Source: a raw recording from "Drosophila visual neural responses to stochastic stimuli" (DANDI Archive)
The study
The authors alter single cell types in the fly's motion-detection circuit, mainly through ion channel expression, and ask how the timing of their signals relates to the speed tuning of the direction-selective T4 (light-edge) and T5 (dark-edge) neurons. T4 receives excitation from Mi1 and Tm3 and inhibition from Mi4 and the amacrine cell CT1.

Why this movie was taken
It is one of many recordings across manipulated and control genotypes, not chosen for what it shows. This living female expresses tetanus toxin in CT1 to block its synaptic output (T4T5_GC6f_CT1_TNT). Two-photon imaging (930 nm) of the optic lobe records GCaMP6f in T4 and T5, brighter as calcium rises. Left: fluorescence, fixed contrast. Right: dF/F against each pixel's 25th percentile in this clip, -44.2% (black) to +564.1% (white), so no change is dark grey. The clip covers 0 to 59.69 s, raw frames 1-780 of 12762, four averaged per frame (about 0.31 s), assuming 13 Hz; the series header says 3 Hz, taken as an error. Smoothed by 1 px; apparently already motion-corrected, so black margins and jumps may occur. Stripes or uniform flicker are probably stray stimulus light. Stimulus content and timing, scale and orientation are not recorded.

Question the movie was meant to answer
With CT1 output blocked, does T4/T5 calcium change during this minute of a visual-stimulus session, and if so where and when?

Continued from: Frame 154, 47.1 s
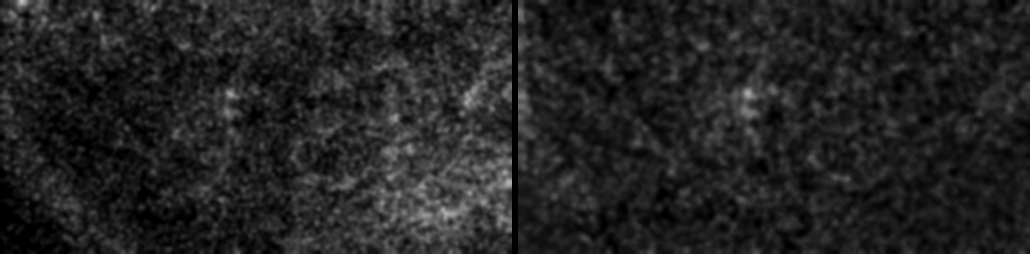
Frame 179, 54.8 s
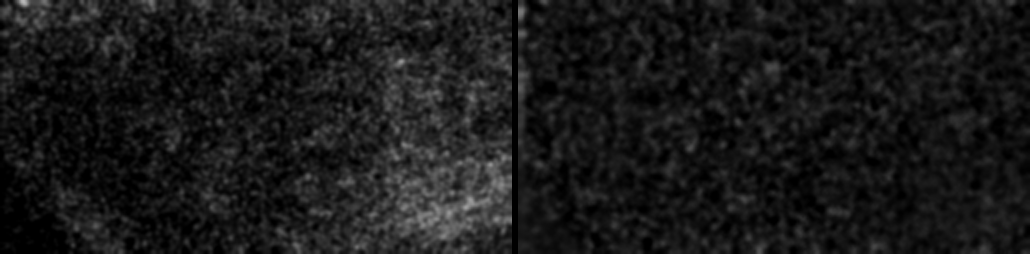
The weak T4/T5 wave finishes its crossing, and the population then stays quiet for the rest of this interval. The small central cluster is still active at 47.4 s; at 47.7 s it has gone dark and a patch of processes at the far corner of the tissue brightens, dimming over the next half second and reaching baseline by about 48.6 s. This is the end point reached by the stronger reversed wave at 35.7 s, so the weak response followed the same retinotopic order, and the order makes two unrelated groups firing by chance unlikely.

Through 54.8 s no group of processes rises together; one faint central spot at the end is barely above noise and may be nothing. Stray stimulus light falls until about 49.5 s and then stays low and steady, so the silence fits the end of a dark edge. The dense band remains in view, which makes a gross loss of focus unlikely, though transients under a second could be missed.

This is another long pause between responses. After nearly a minute, calcium still returns to the level of earlier pauses, so with CT1 output blocked, activity does not visibly build up from one response to the next.

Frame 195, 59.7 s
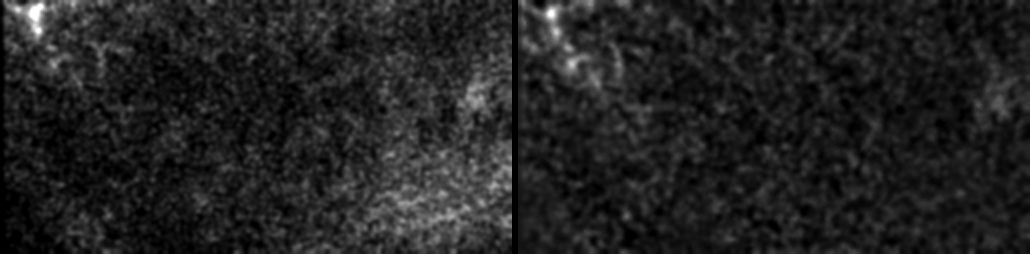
T4 and T5 end the minute by responding again, at one site and then at a distant one. The pause lasts through 57.2 s. By 57.8 s calcium has risen in a compact patch beside the dense band and in a slender strand that runs along the band toward it, probably a neurite of the same or neighbouring cells. The strand fades over the next second, while the patch holds and then dims in place by 59.7 s. By then beaded, branching processes at the far corner of the tissue are strongly active.

This repeats the order of 8.9 to 11.1 s, when a patch beside the band rose and faded and the corner lit up about two seconds later. Stray stimulus light is rising again as well, about 49 s after its first rise, so the first light edge is probably being shown once more, with T4 the likeliest responder. The clip ends before any wave can cross the centre. A slight image shift at 59.7 s cannot explain such separate changes. With CT1 output blocked, responses through this minute are local, ordered and self-ending; whether CT1 loss alters their size or direction selectivity needs matched controls and a known stimulus.

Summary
T4 and T5 compare light signals from neighbouring points and respond best to edges moving in one direction, T4 to light edges and T5 to dark edges (PMC5582866). Mi1 and Tm3 excite T4; Mi4 and CT1 inhibit it. Here tetanus toxin should block CT1's GABA release, leaving Mi4 onto T4.

The population is quiet, apart from a uniform brightening at 0.3 s, until a patch beside the dense band responds at 8.9 s. From 11.1 to 13.8 s calcium travels from the far corner through central neuropil to the band, then fades, with a flare at 14.8 s. The group there responds weakly at 20.3 to 21.5 s. A second wave takes the same path from 23.4 to 26.2 s. From 32.9 to 35.7 s a third runs the opposite way, from the band to the corner, and the patch follows at 36.6 to 38.5 s. A weak fourth wave repeats that direction from 45.8 to 47.7 s. Patch and corner respond again at 57.8 to 59.7 s.

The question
Yes: T4/T5 calcium changes repeatedly with CT1 output targeted. The tissue is quiet at 0.0 s; 13.2 and 25.2 s show strong responses above the band, 34.8 s joint central and border activity, 35.7 s the corner, and 59.7 s the corner while the patch fades. No group rises clearly from 26.8 to 32.6, 39.1 to 45.5 and 48.6 to 57.2 s. Stray stimulus light rises near waves one, three and the last, and falls near two and four, with a similar course in other flies including controls. Visual drive by light and dark edges is therefore likely, with T4 and T5 respectively the probable carriers, though the stimulus itself is not recorded. A toxin-only control also shows local light-edge responses at matching times. CT1's effect on size, timing or selectivity cannot be judged without matched planes and proof of silencing.

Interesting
1. Opposite directions use two neighbouring, parallel strata: the first two waves one, the reversed waves another further from the band. Sites in the first stratum reach 160 to 376% dF/F for the first dark edge but 26 to 42% for the reversed one. They may be lobula plate layers of opposite preference, still selective without CT1 output. Confidence is moderate, since each condition was seen once. Repeated edges in known directions, with matched controls, would test it.

2. The border strip moves in step with the central activity but responds strongly to light edges in both directions and only weakly to dark ones. It may be the T4 dendrite layer, where subtypes of all directions mix. Confidence is low to moderate. Labelling T4 alone would test it.

3. Slender strands along the dense band rise at 13.2, 32.9 to 34.8, 37.2 and 57.8 s, all while stimulus light is rising or high, but not during the dark-edge waves. They may be mainly T4 neurites. Confidence is low, because a small focus change could reveal or hide fine processes. Sparse labelling with a calcium-insensitive red marker would test it.

